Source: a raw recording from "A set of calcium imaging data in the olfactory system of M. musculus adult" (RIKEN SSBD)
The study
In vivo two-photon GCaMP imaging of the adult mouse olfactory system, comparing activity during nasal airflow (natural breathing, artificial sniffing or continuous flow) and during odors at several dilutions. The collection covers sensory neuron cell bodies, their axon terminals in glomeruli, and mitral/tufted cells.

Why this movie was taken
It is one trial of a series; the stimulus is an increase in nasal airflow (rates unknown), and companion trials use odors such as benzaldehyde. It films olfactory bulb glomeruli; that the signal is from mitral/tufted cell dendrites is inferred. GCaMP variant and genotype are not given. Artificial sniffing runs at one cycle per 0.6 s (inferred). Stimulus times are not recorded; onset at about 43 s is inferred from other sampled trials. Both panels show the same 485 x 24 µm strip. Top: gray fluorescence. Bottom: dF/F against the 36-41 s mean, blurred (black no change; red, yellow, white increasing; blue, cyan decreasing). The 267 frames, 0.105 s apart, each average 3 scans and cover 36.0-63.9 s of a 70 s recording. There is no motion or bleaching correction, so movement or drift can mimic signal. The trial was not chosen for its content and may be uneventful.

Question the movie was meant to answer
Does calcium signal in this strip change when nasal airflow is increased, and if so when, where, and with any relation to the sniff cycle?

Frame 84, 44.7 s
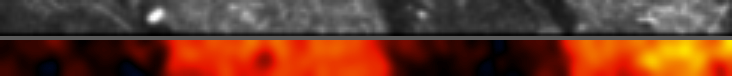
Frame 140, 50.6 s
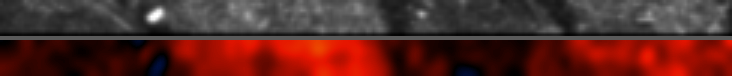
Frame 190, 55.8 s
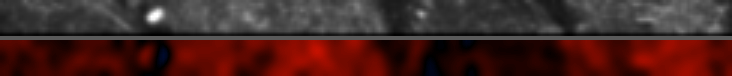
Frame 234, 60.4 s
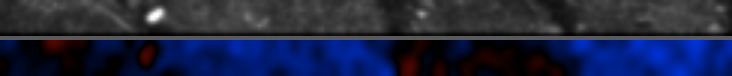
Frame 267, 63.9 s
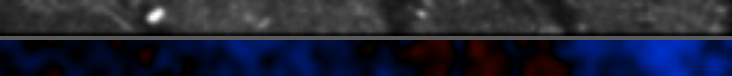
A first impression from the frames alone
Post-response undershoot confined to flow-driven glomeruli, deepening late and recovering unevenly. Seen: after about 56.2-56.6 s only the two driven regions fall below their pre-stimulus mean, and they stay low for about 7 s. Neuropil between the gaps stays near or slightly above baseline, so uniform bleaching fits poorly. The undershoot is not a simple recovery. In the kymograph the large region partly recovers near 58 s and 60 s, is lowest around 61-62.7 s, then returns close to baseline by about 63.1-63.7 s. The tissue beyond the second gap is still low at 63.9 s. Known: sensory adaptation and interneuron inhibition can both follow strong drive. Inference: a low that deepens 5 s after offset is not what adaptation relaxing from offset would give, so slow inhibition, network state or a slow focus change may add to it. In the companion odor trial the far patch also ended low, which weakens the claim there but not in the large region.

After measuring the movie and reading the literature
Airflow-driven smell-bulb regions dip after extra airflow
In one trial, two mouse olfactory-bulb regions that responded to about 12 seconds of stronger nasal airflow then fell roughly 10-18% below their starting brightness for at least six seconds and pulsed less with each artificial sniff; the cause was not tested.

What cannot be tested comes first. There is one flow-step trial, no repeat, no unstimulated trial, no flow trace and no reference channel. Cause and mechanism are therefore open.

What is seen: two regions, one large beside the bright body (G1) and one beyond the second gap (G2), pulse with each artificial sniff before the step and respond strongly to it. When the response ends near 56 s, both drop below their earlier level, G1 by 10-14% and G2 by 16-18%, for at least six seconds. Ten of ten sniff beats in each region lie below the lowest pre-stimulus beat. Registration does not alter this. Far-left and middle tissue stay mostly within a few percent, but the dark gap beside G2 dips as well and a bright spot brightens, which indicates some drift.

The first reader's late deepening fails: undriven far-left tissue falls at the same rate as G1, and G2 rises. The argument against adaptation that rested on it falls too. Uneven recovery rests on about one second.

The per-sniff pulse also shrinks, to about two thirds to three quarters in G1 and about half in G2, more than proportional dimming predicts. This favours less ongoing airflow-driven activity. Defocus onto less responsive tissue could do the same; tissue structure during the dip resembles that just before the step, which argues against a large focus change but not a small one.

The odor trial cuts both ways. G1 was odor-driven yet showed no clear dip, although upward drift could hide one. G2 was not excited, yet dipped in ten of ten beats with weaker pulses, while its structure changed for part of that time. That G2 result speaks against a flow-specific aftereffect. G1 also fell 6.5% before any odor response, so spontaneous shifts of about half its flow-trial dip occur.

Frame averaging, blurring and color mapping could not create the dip, which is in the gray panel; lack of drift and bleaching correction could contribute, and the excerpt hides full recovery.

Best reading: temporary weakening of ongoing airflow drive, probably adaptation, at about 0.4. Lower delivered flow afterward, slow inhibition, and optical change remain. The nearest paper opened, PMC13066794, reports inverted post-odor activity in mitral/tufted glomeruli. PMC4585128 shows habituation and PMC13116878 airflow-driven resting calcium. What is left as new is the pure airflow stimulus and the shrinking sniff pulse, in one trial. The probable source paper was not available.

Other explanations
1. Delivered flow or nasal patency lower after the step than before (about 0.2). For: would cut mean and sniff amplitude together in the same regions. Against: nothing in the pixels; sniff rate stays 1.65-1.68 Hz, with a small phase lag of roughly 10-20 degrees in G2, which neither supports nor excludes it.
2. Slow bulb inhibition, e.g. GABA-B (about 0.15). For: lasts seconds, in driven regions. Against: its special evidence, late deepening, is not specific. Odor-driven regions show no clear dip.
3. Drift, focus, bleaching or blood dimming as main cause (about 0.2). For: drift up to about 1 um, bright-spot and gap-2 changes, no reference channel, and defocus could lower mean and sniff amplitude together. In the odor trial G2's structure did change strongly (correlation with its early baseline 0.64 at 57-59.5 s), though it recovered to 0.955 at 59.5-62 s while the dip persisted. Against, for the flow trial: structure in the dip matches just-before-stimulus structure well (C-E 0.962 in G1, 0.964 in G2; early baseline-to-baseline 0.985 and 0.976), the dip follows response offset within about 1 s, and pure proportional dimming would leave amplitude/brightness unchanged. Not excluded.
4. State change or slow spontaneous fluctuation coinciding with offset (about 0.05). Needs no-stimulus trials.

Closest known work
Nearest, opened: PMC13066794. Mouse mitral/tufted glomerular dendrites show post-odor patterns inverted relative to the odor response, lasting seconds (7 sessions, 4 mice). Same: inverted aftereffect, same structure as inferred here. Left as new here: the stimulus is airflow alone, and sniff amplitude shrinks with the mean; one trial only.
Also opened: PMC4585128, responses reduced for minutes after 30 s of odor, attributed to peripheral adaptation; odor tests, not ongoing flow signal. PMC13116878, basal glomerular calcium partly airflow-driven, reduced by nostril plugging; no flow step in passages read. PMC8059884, overt mitral/tufted suppression often co-occurs with glutamate input below baseline, consistent with input loss; odor. PMC5719977, mitral adaptation to about half in 15 s of odor. PMC3027679, flow rate alters spontaneous activity in rat bulb. PMC7378796, sniff locking without odor. None of the passages read reports a dip after a pure flow step.

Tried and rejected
Late deepening specific to G1: rejected. Lateral motion as cause: registration leaves values unchanged. Large focus change in the flow trial: not seen in structure, small axial shifts remain possible. Proportional dimming alone: disfavoured by amplitude/brightness, but defocus onto less responsive tissue is not tested by this ratio. Body as a brightness standard: unusable, display-saturated (maximum about 980-990 of 1000 in all epochs); its centroid was contaminated by G1 signal. Processing: frames are means of 3 scans at fixed contrast, no duplicates, no zero-clipped gray pixels. The color panel is derived from the same data and is not independent confirmation. Detector offset is not subtracted, so percentages are understated. The excerpt stops at 63.9 s, so recovery is cut off.

